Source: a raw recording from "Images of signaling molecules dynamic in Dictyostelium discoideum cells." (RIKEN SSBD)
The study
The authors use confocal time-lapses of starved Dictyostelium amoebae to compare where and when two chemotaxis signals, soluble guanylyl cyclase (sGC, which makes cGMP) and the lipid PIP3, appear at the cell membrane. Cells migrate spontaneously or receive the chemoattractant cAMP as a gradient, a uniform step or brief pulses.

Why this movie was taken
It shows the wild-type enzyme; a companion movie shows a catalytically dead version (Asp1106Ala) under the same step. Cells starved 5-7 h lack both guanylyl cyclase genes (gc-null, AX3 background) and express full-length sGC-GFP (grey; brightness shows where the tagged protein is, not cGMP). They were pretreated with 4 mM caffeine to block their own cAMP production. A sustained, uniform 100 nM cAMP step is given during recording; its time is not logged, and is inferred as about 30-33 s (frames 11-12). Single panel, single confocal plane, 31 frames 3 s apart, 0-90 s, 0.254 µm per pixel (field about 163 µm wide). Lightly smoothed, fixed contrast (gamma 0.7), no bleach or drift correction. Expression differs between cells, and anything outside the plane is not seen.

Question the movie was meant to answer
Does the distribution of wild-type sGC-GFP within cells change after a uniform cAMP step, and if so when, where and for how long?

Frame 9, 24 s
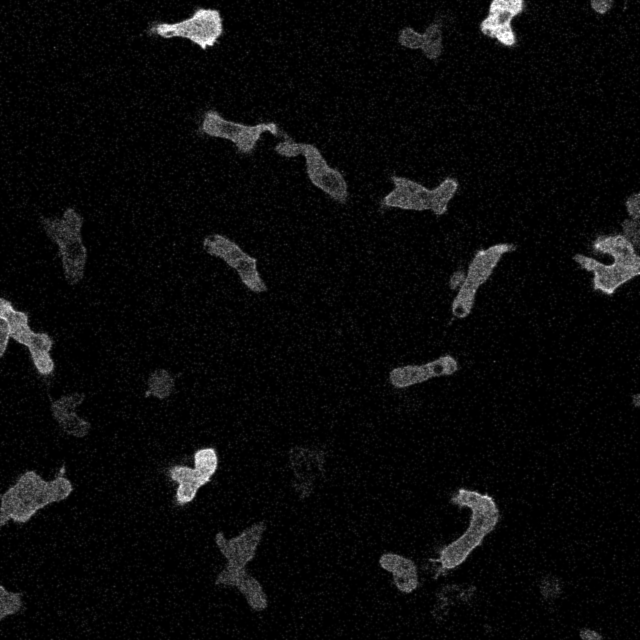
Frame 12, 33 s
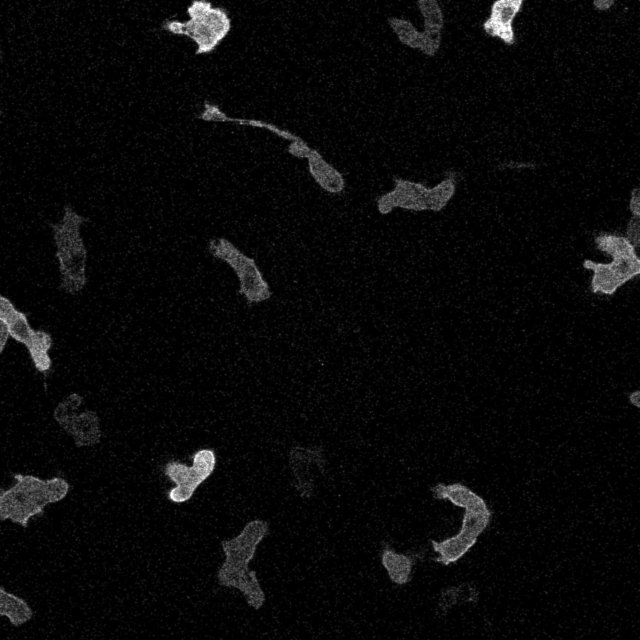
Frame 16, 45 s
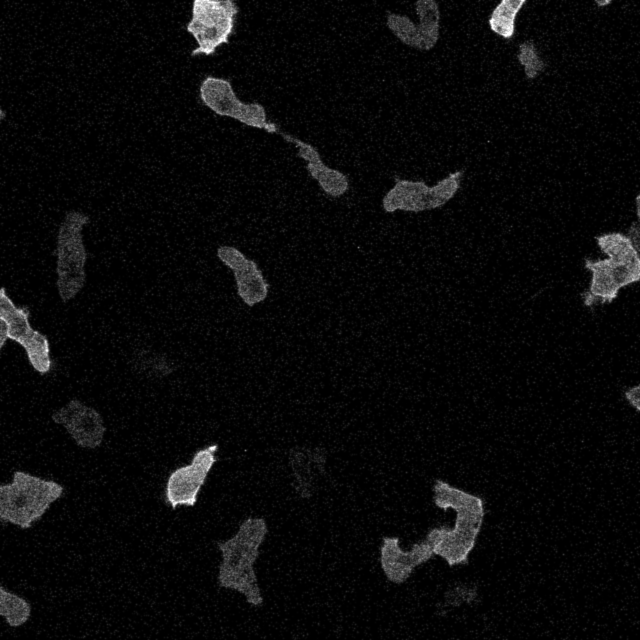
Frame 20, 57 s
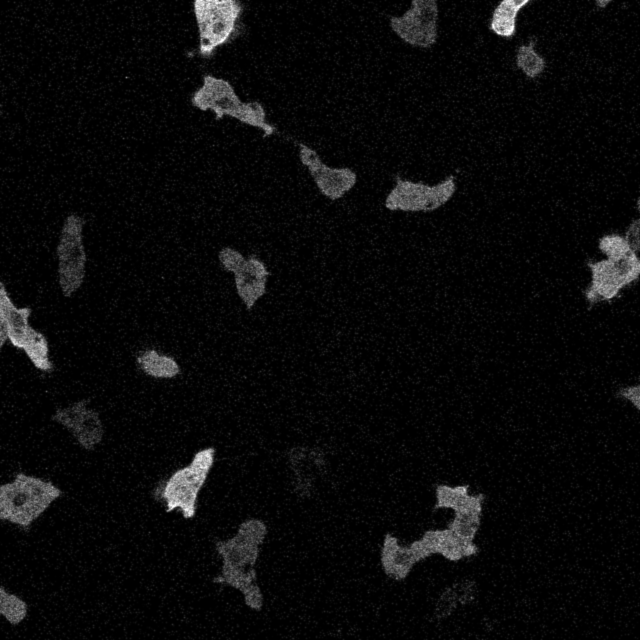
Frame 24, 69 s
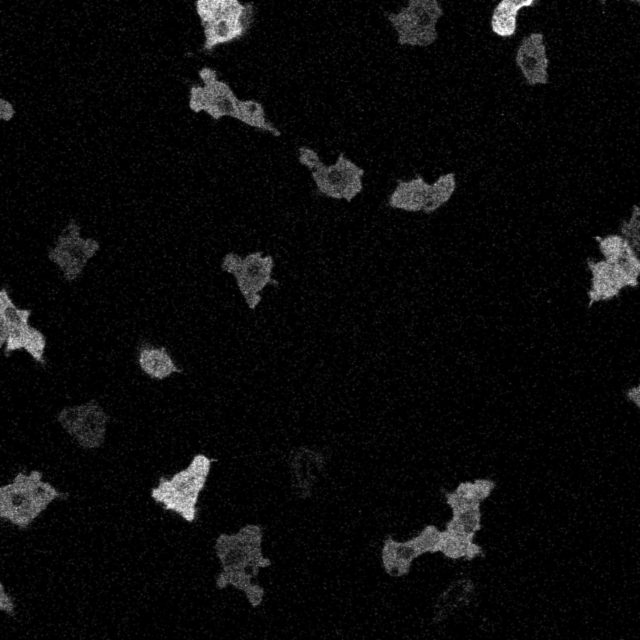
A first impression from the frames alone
SGC makes one synchronous visit to the cortex and leaves although cAMP should persist. Seen: a faint start at 33 s, near-continuous rims with a dimmer cytosol at 36-39 s, decline from 42 s, and a cytosol that nearly matches the edge by 57 s. Rim and cytosol change in opposite directions, so this is relocation and not bleaching. From other work, sGC binds cortical F-actin, and cGMP acting through GbpC can destabilise that binding. Inference: release under sustained stimulus needs an active off-switch, either upstream adaptation, product feedback or actin turnover. This movie alone cannot tell them apart.

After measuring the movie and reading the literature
Enzyme visits cell edge briefly, then is released
After a sudden attractant signal, the enzyme that makes cGMP jumps to the cell edge for about ten seconds and then leaves in 12 of 13 responding amoebae, while a version that cannot make cGMP largely stays in 10 of 15, which fits the published idea that its own product helps switch it off.

Limits first. No buffer-only control, gbpC-null cells, F-actin or cGMP signal is available, and there is one movie per construct. The mechanism is therefore untested here.

Starved Dictyostelium cells received a uniform, sustained cAMP step while a confocal followed GFP-tagged soluble guanylyl cyclase (sGC), which makes cGMP. The reader's observation holds. Across 14 wild-type cells the edge-to-interior ratio rises from 1.02 at 33 s to 1.64 at 36-39 s, and is 1.08 at 45 s and 0.94 at 48 s. The interior dims in 14/14 and the edge brightens in 11/14; 10/14 exceed three times their own noise. Twelve peak at 36 or 39 s, two at 42 s. Of 13 responders 12 have lost more than half the rise by 54-63 s; one has not. Bleaching cannot do this, as the interior later recovers above baseline in 11/14. The image is a single plane without projection or averaging, and gamma was inverted. Liquid addition did disturb the field at frame 12.

The reader said this movie alone cannot separate upstream adaptation, product feedback and actin turnover. That is right. The companion movie goes further: enzyme that cannot make cGMP (Asp1106Ala) moves to the edge similarly (1.54), in 15 of 19 cells, and 10 of those 15 keep at least half the rise at 54-63 s. Median remaining rise is 1.02, against -0.25 for wild type (p=0.0004), and brightness matching preserves this. Twelve of 15 cells still tracked at 138-150 s remain above 1.1.

Three results go the other way. Five of 15 dead-enzyme cells do let go. A cruder fixed mask, which misplaces the edge of bright cells, makes that 11 of 17. And dead-enzyme cells are rounder; matched for shape, the late ratio differs (p=0.04) but the remaining rise only weakly (p=0.09, 7 vs 8 cells). Within either movie, shape does not predict persistence. So catalytic activity is the likely main cause of release (about 75%), with some release by another route, perhaps adaptation or actin turnover.

None of this is new. The files are named as a figure-panel pair, so the source evidently makes the comparison, although I could not open it. The nearest paper opened, PMC10933043, describes uniform-cAMP recruitment, F-actin dependence, and cGMP acting through GbpC as delayed negative feedback. What is left is the cell-by-cell count. A slight undershoot afterwards (0.88 at 90 s) is beyond noise in only 4/14 cells and may be flattening. Real, expected, low interest.

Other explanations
Upstream receptor adaptation or the actin pulse ending: predicts release of the dead enzyme too; seen in 5/15 (11/17 with the biased mask), so a contribution is likely, but 10/15 keep it; about 15% as main cause. Cell shape, polarity or clone difference between the two lines: shape matching weakens the difference (p=0.04 and 0.09), so not excluded; about 7%. Focus or mechanical disturbance by addition: real at frame 12, but both movies were handled alike, core falls while rim rises in 11/14, and cytosol stays sharp after release; about 3%; the buffer control that would settle it is absent. Bleaching or display scaling: excluded as main cause (background flat; core above baseline later in 11/14). Loss of cAMP: not measured; unlikely as the dead enzyme mostly stays under the same step.

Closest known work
Nearest: PMC10933043 (opened passages): whole-membrane sGC after uniform cAMP (crediting Veltman et al. 2005), F-actin dependence, and cGMP/GbpC delayed negative feedback. Same phenomenon and mechanism; no per-cell time course in the passages read. Left as new: only the per-cell counts and timing for this movie pair, which the source figure may already plot. PMC2729408 (opened): dead sGC still goes to the leading edge; no release kinetics. PMC7877599 (opened): sGC-GFP in F-actin-rich protrusions, lost with latrunculin. PMC11988041 (opened): review; sGC binds cortical F-actin and has a cyclase-independent role. Veltman et al. 2005 and Veltman and Van Haastert 2006: not opened.

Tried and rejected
Fixed-threshold mask: sets the edge outside bright cells, so its ratio depends on brightness; it agrees for wild type but shows weaker persistence of the dead enzyme (median residual 0.37; released 11/17; half-time 18 vs 12 s). Reported as adverse, replaced by per-cell outlines. A check returned nothing; a check gave NaN ratios (only area, circularity and clipping used). Two dead-enzyme cells never rose (peak mean below 1) and four of 19 were not responders. Undershoot: only 4/14 beyond 2 SD. Frame-12 gradient as a cAMP wave: cannot be told from scan order. Could raw-data handling make it? There is no projection or averaging: single plane, smoothing and fixed contrast in all frames, gamma inverted before measurement. A single plane could miss protein above or below it, and flattening can change edge contrast, but it would have to do so differently in the two movies. Clipping understates bright rims.

